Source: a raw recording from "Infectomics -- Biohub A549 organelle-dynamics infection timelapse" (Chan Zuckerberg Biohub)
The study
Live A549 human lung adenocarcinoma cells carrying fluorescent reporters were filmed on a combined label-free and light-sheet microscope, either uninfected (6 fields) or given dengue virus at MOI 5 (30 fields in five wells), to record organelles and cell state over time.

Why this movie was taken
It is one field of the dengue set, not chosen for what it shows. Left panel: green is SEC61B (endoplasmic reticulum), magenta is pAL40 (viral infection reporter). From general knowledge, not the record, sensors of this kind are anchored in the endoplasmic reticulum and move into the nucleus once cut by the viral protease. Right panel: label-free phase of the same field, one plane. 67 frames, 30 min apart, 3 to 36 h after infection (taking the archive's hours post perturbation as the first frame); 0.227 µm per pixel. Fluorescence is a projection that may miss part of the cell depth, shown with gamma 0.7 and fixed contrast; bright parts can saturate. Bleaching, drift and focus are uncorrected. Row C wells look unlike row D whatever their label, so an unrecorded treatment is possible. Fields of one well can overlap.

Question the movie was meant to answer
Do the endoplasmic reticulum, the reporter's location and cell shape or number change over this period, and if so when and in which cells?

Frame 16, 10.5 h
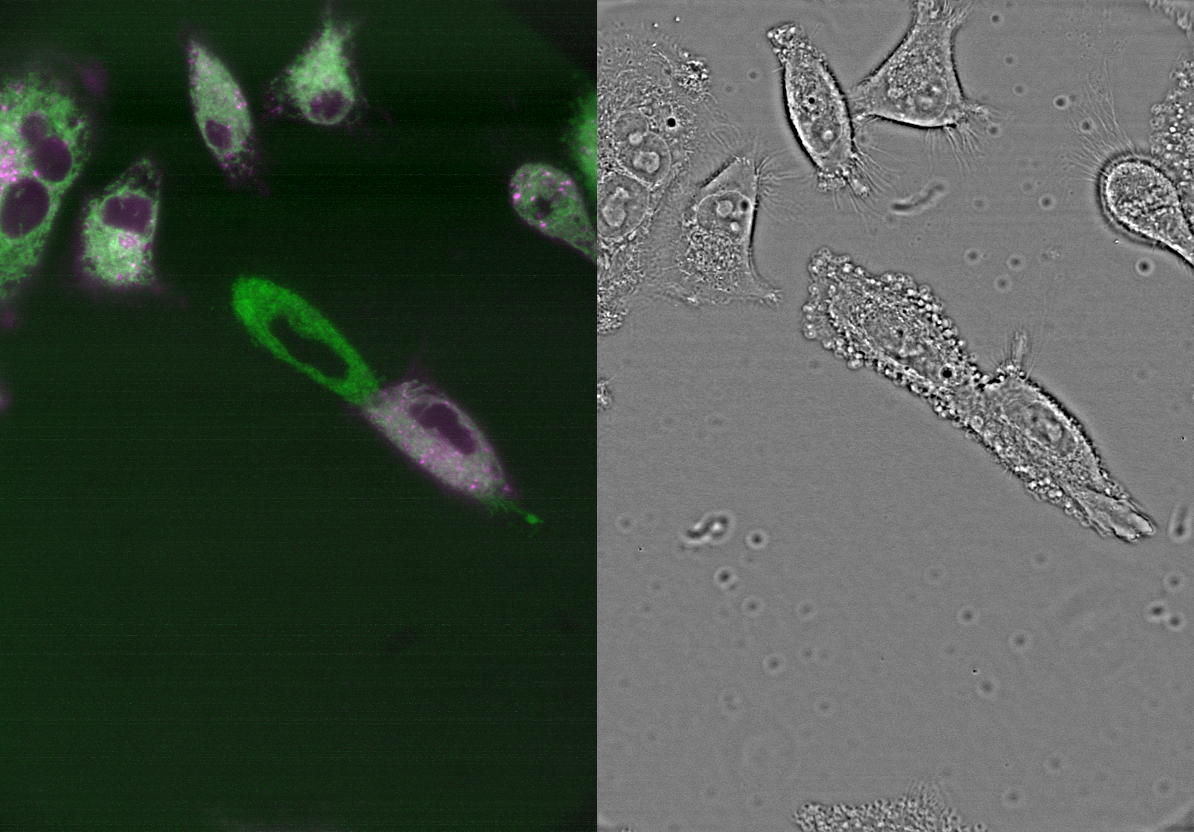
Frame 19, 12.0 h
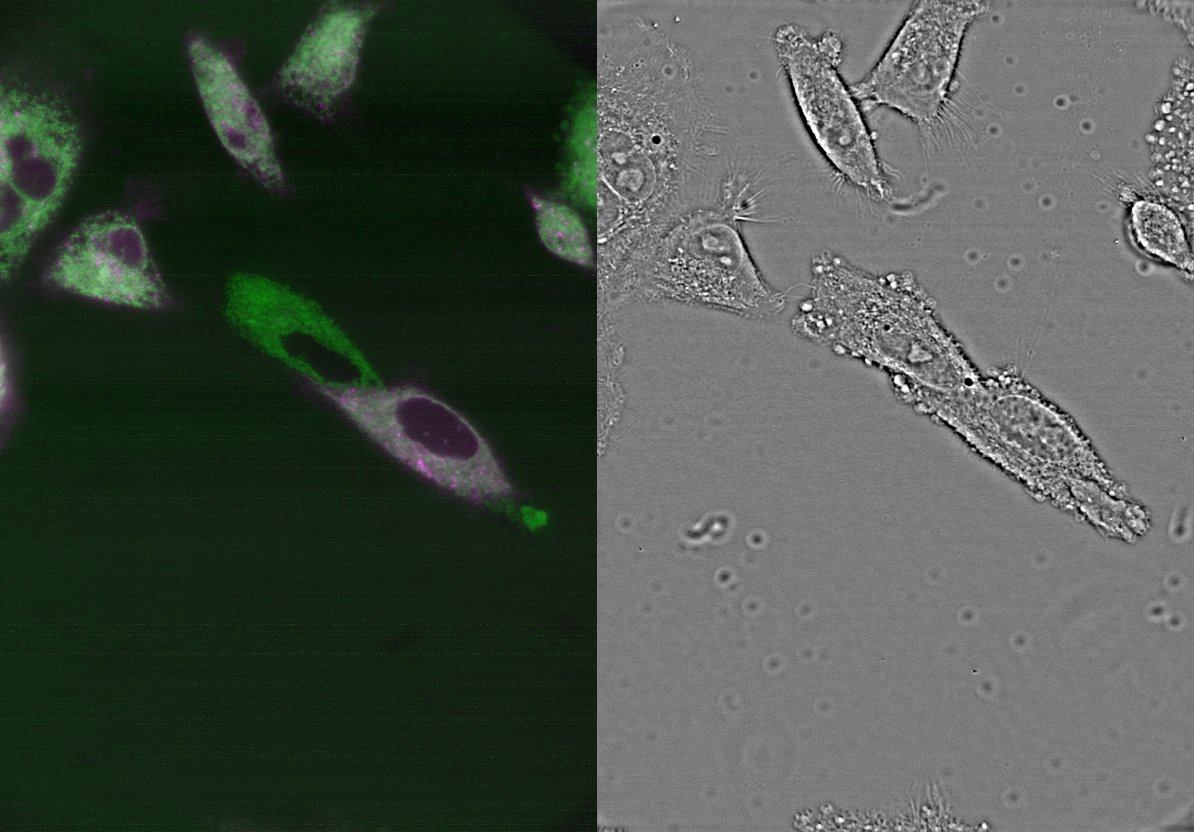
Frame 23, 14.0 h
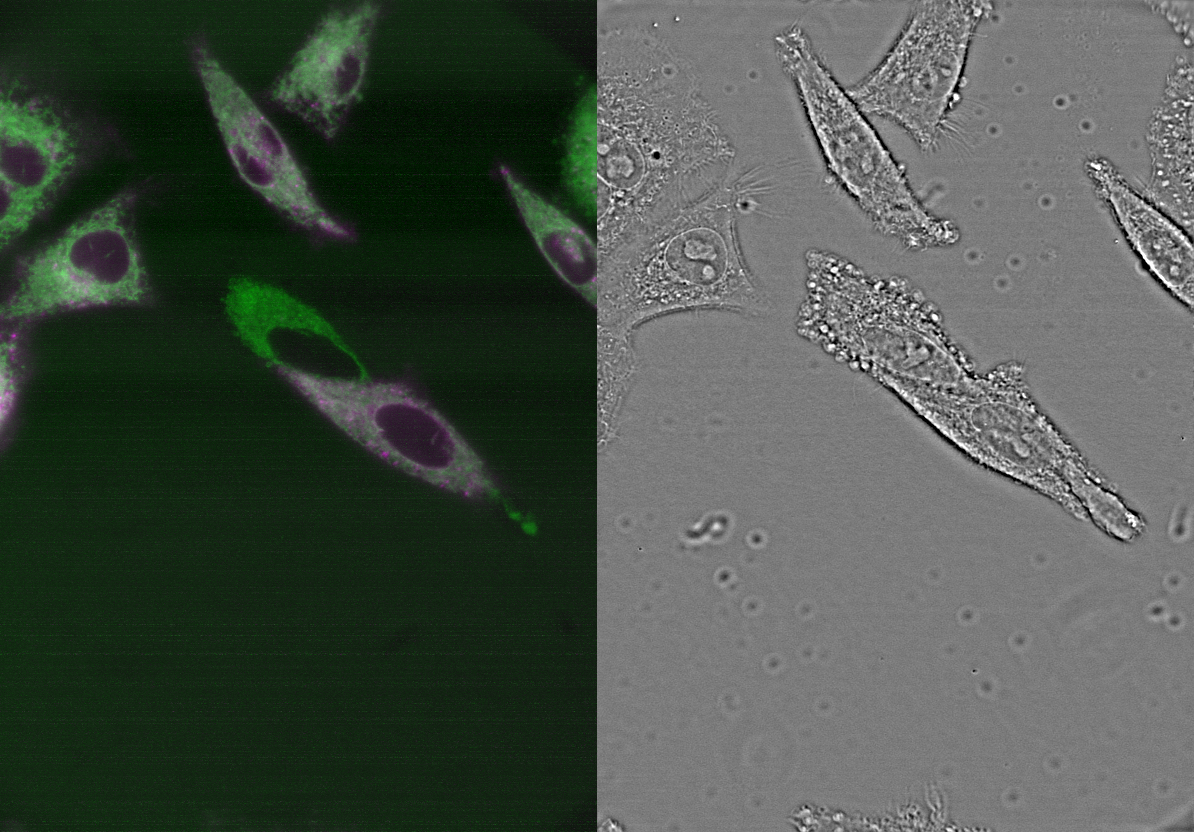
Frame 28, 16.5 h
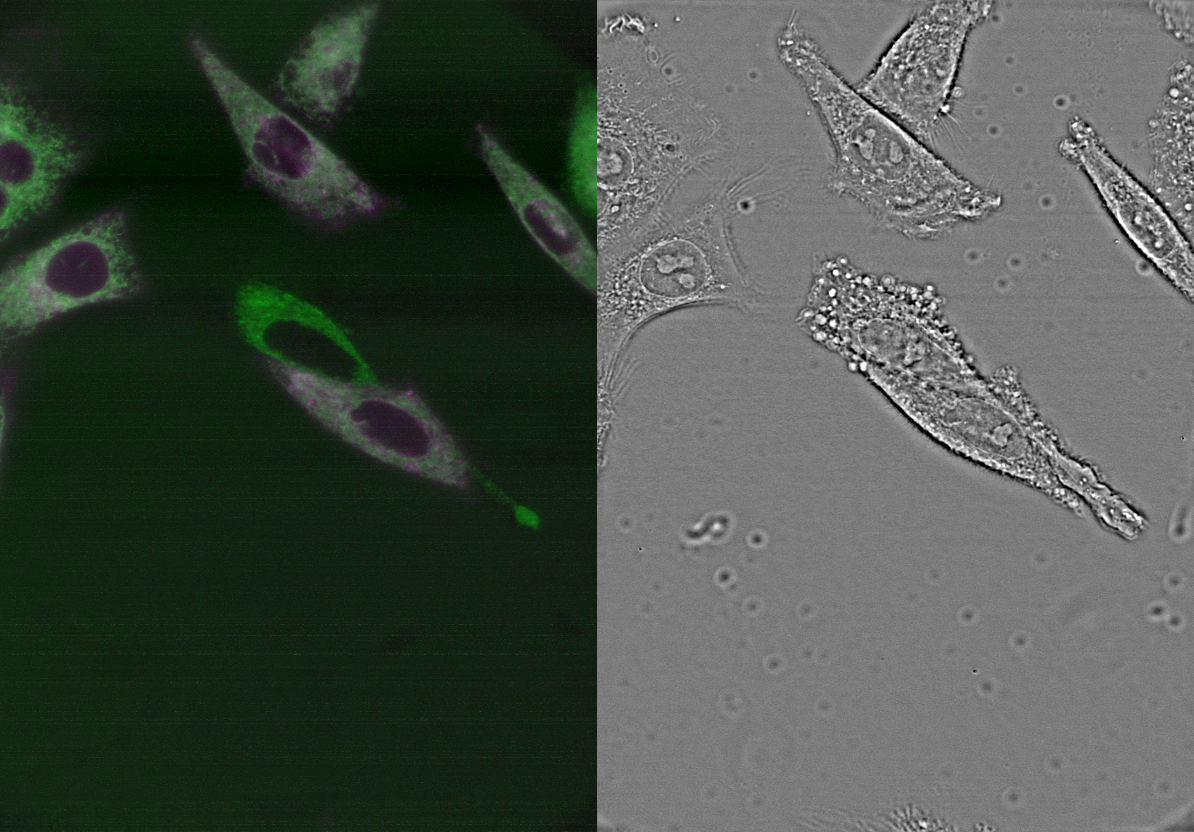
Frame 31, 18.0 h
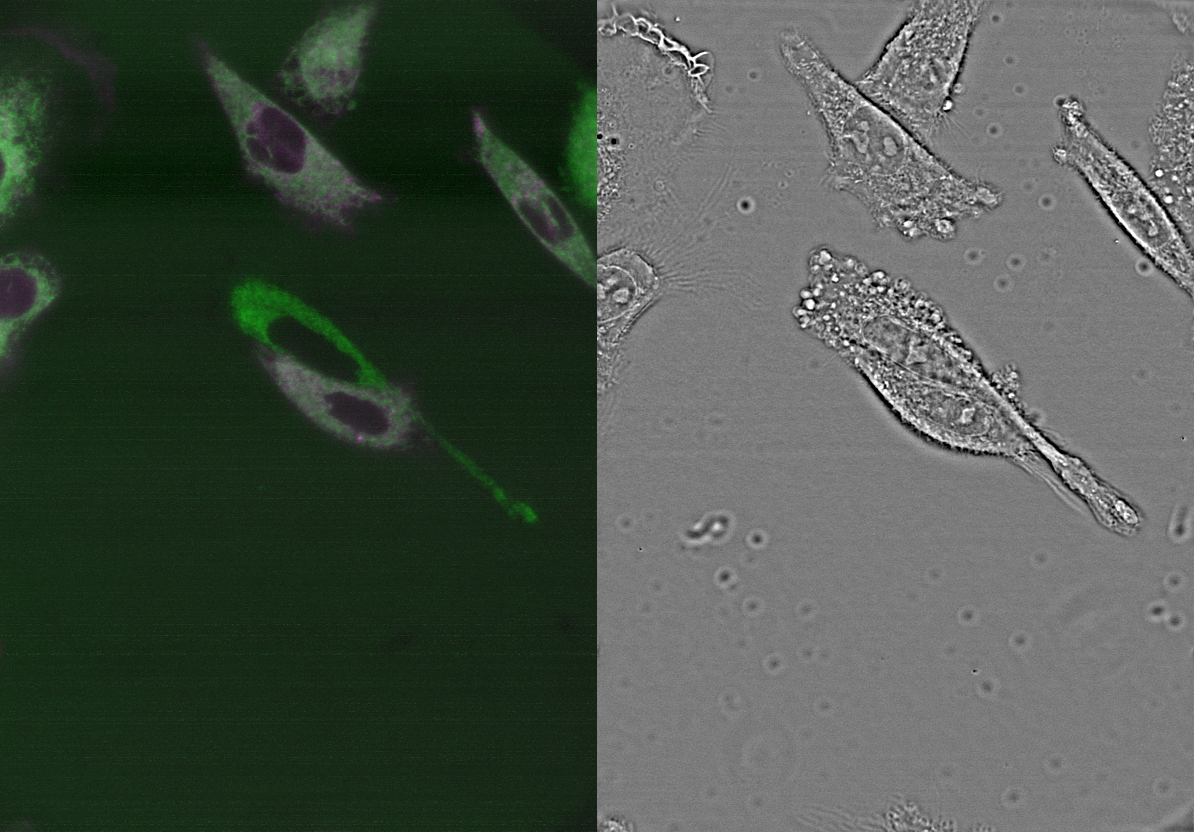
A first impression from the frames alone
ER leaves an anchored process, persists as a bead on a thread, then refills the process in about an hour, ahead of the nucleus. Seen: SEC61B thins to a beaded strand by 10.5 h, a far lump grows by 12.0 h, nearly vanishes at 13.0 h and re-forms. A thread and bead remain at 16.0-18.0 h, and by 19.0 h a broad ER-filled arm occupies the same place. Phase shows the process throughout, and the nucleus shifts that way more gradually. Known: ER tubules follow microtubules and are moved by motors. Inference: the retained strand or its microtubule track may act as a memory of the process, allowing rapid re-invasion without new protrusion. Bulk cytoplasmic flow driven by contraction at the blebbing end is an equally good explanation.

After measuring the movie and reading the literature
ER empties from a cell arm, then refills
In one cell, the endoplasmic reticulum (ER) withdrew from a long arm after another cell touched it, survived as a thread with a blob at the tip, and filled the shaft but not the tip again within about an hour as the neighbour moved off.

What cannot be tested comes first: the cause. There is one event in one cell, no z-planes, no marker for cytosol or microtubules, and 30-minute sampling.

The sequence itself is real. Early on, the arm of the spindle-shaped cell is full of ER. A magenta-positive neighbour touches the cell at frame 5. Tip ER then falls from 228 to 48 between frames 6 and 8, and the nucleus moves back from 48 to 29 µm along the axis by frame 16. The neighbour spreads over the arm. A lump of ER gathers at the tip, is almost lost at 13.0 h just after the tip blebs and turns smooth, and re-forms. By 16-18 h a strand about 3 µm wide joins it to the cell.

Between 18.0 and 19.0 h, as the neighbour draws off to the other side, distal ER rises from 109 to 478 and the strand widens from 3.4 to 8.6 µm. In phase the shaft broadens with it. The nucleus follows over hours. So ER leads the nucleus, as the first reader said. But the tip does not refill: its bead goes, and the ER stops short. That argues against the bead as a seed or a memory.

The emptied stretch matches the neighbour's footprint, which suggested that it squeezed the arm. A direct timing test weakened the simple form of that idea. Emptying began at the uncovered tip when 1-11% of the arm band was covered, and 5-13 µm of uncovered shaft stayed thin for about 2.5 hours. Contact with the neighbour, with a block at the neck, still fits best (about 50%), but contraction and relaxation of the cell itself (30%) is a serious rival.

The projection may exaggerate the change. Summed ER of both cells rose 24% at refill, other cells 4%, and proximal ER did not fall, so some had been stacked, masked or outside the imaged depth. In four usable frames, though, the neighbour's dark nucleus showed no strand or filled arm behind it, and the thin strand was seen where nothing covered it.

The full cycle was noticed in 0 of 5 other movies; bead or thread shapes in 2 of 5, one of them uninfected. The reporter stays out of nuclei here but enters them in D3, so infection explains nothing. The record reports none of this. Nearest opened is work on bleb inflation by cytoplasm redistribution. This is an uncommon-looking example of ordinary redistribution inside a cell.

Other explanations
1. The spindle cell contracted and later relaxed by itself (or as a reaction to touch) and the neighbour took the space: about 30%. For: emptying starts at the uncovered tip; uncovered shaft stays thin; blebs grow at both ends; tails thin without an overlying cell. Against: onset within about 1 h of contact and release with the neighbour's departure.
2. ER mainly hidden, masked or outside the projection: about 13% as the whole story, likely a contributor. For: visible ER drops by about 500 over frames 18-21 and rises by a similar amount at 31-33. Against: nuclear window, thin strand in uncovered shaft, uncovered tip emptying.
3. Microtubule-guided re-invasion or memory held by the strand: about 6%. For: the strand is visible before refill and ER leads the nucleus. Against: bead vanishes, tip stays nearly empty, the process itself widens and the nucleus moves.
4. Bead belongs to the neighbour: about 1%. It lacks magenta and is joined to the spindle cell's strand at frames 31-32.
5. Infection effect: not supported. The reporter stays out of nuclei in this field but enters them in D3_0007, and a bead occurs in an uninfected well.

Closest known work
Nearest opened: PMC6391022 (passages), zebrafish primordial germ cells: bleb inflation occurs by redistribution of cytoplasm within the cell, without marked volume change. Same: material inside one cell flows into a protrusion. Differs: blebs over seconds, in vivo, no neighbour and no ER marker. Left as new: only that an existing arm's ER thinned to a strand with a tip bead for hours and its shaft then refilled, in 1 cell.
PMC7817837 (opened, passages): cytoplasm fluidity in blebs of DLD1 cells; no emptied and refilled process in the passages read.
PMC8355327 (opened, only a reference-list passage returned; abstract): ER tubule dynamics in Vero and MRC5 cells; bears on the tubule rival.
PMC7480866 (not opened, abstract): model of migration with rear squeezing and hydrodynamics.
PMC6362286 (not opened, abstract): ER tubules retract from higher-order dendritic branches in atlastin mutants; genetic and neuronal.
PMC11236710 (not opened, abstract): ER-plasma membrane contact gradients in migrating cells; different question.
No hit described ER displaced from an arm by a crossing cell; the search was narrow and one query gave irrelevant hits.

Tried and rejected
Drift: under 1 px. One-frame illumination jump: other cells changed about 4% from frame 31 to 33. Saturation in the refill frames: the 99th percentile is well below 255. Transfer from visible proximal ER: rejected, it did not fall. ER fully hidden by the neighbour: rejected as the whole story, with 4 usable windows. Simple pressing, with ER lost where covered and regained where uncovered: tested by coverage against uncovered width and failed in its simple form. Lag correlations of coverage with tip ER: trends in one event, opposite in sign in the two periods (-0.29 and 0.95 at zero lag), not used as evidence; the 'edge' column of that call picks up noise and is not used. Automated phase widths are too dilated, so contours over phase were used.
Projection, averaging or excerpting: every frame was available, so excerpting is not the cause. The projection may miss or mask depth and probably exaggerates both the loss and the refill; it does not explain a thin strand and an emptying tip where no neighbour lay. The conversion from 8-bit, gamma-encoded video makes intensities approximate.

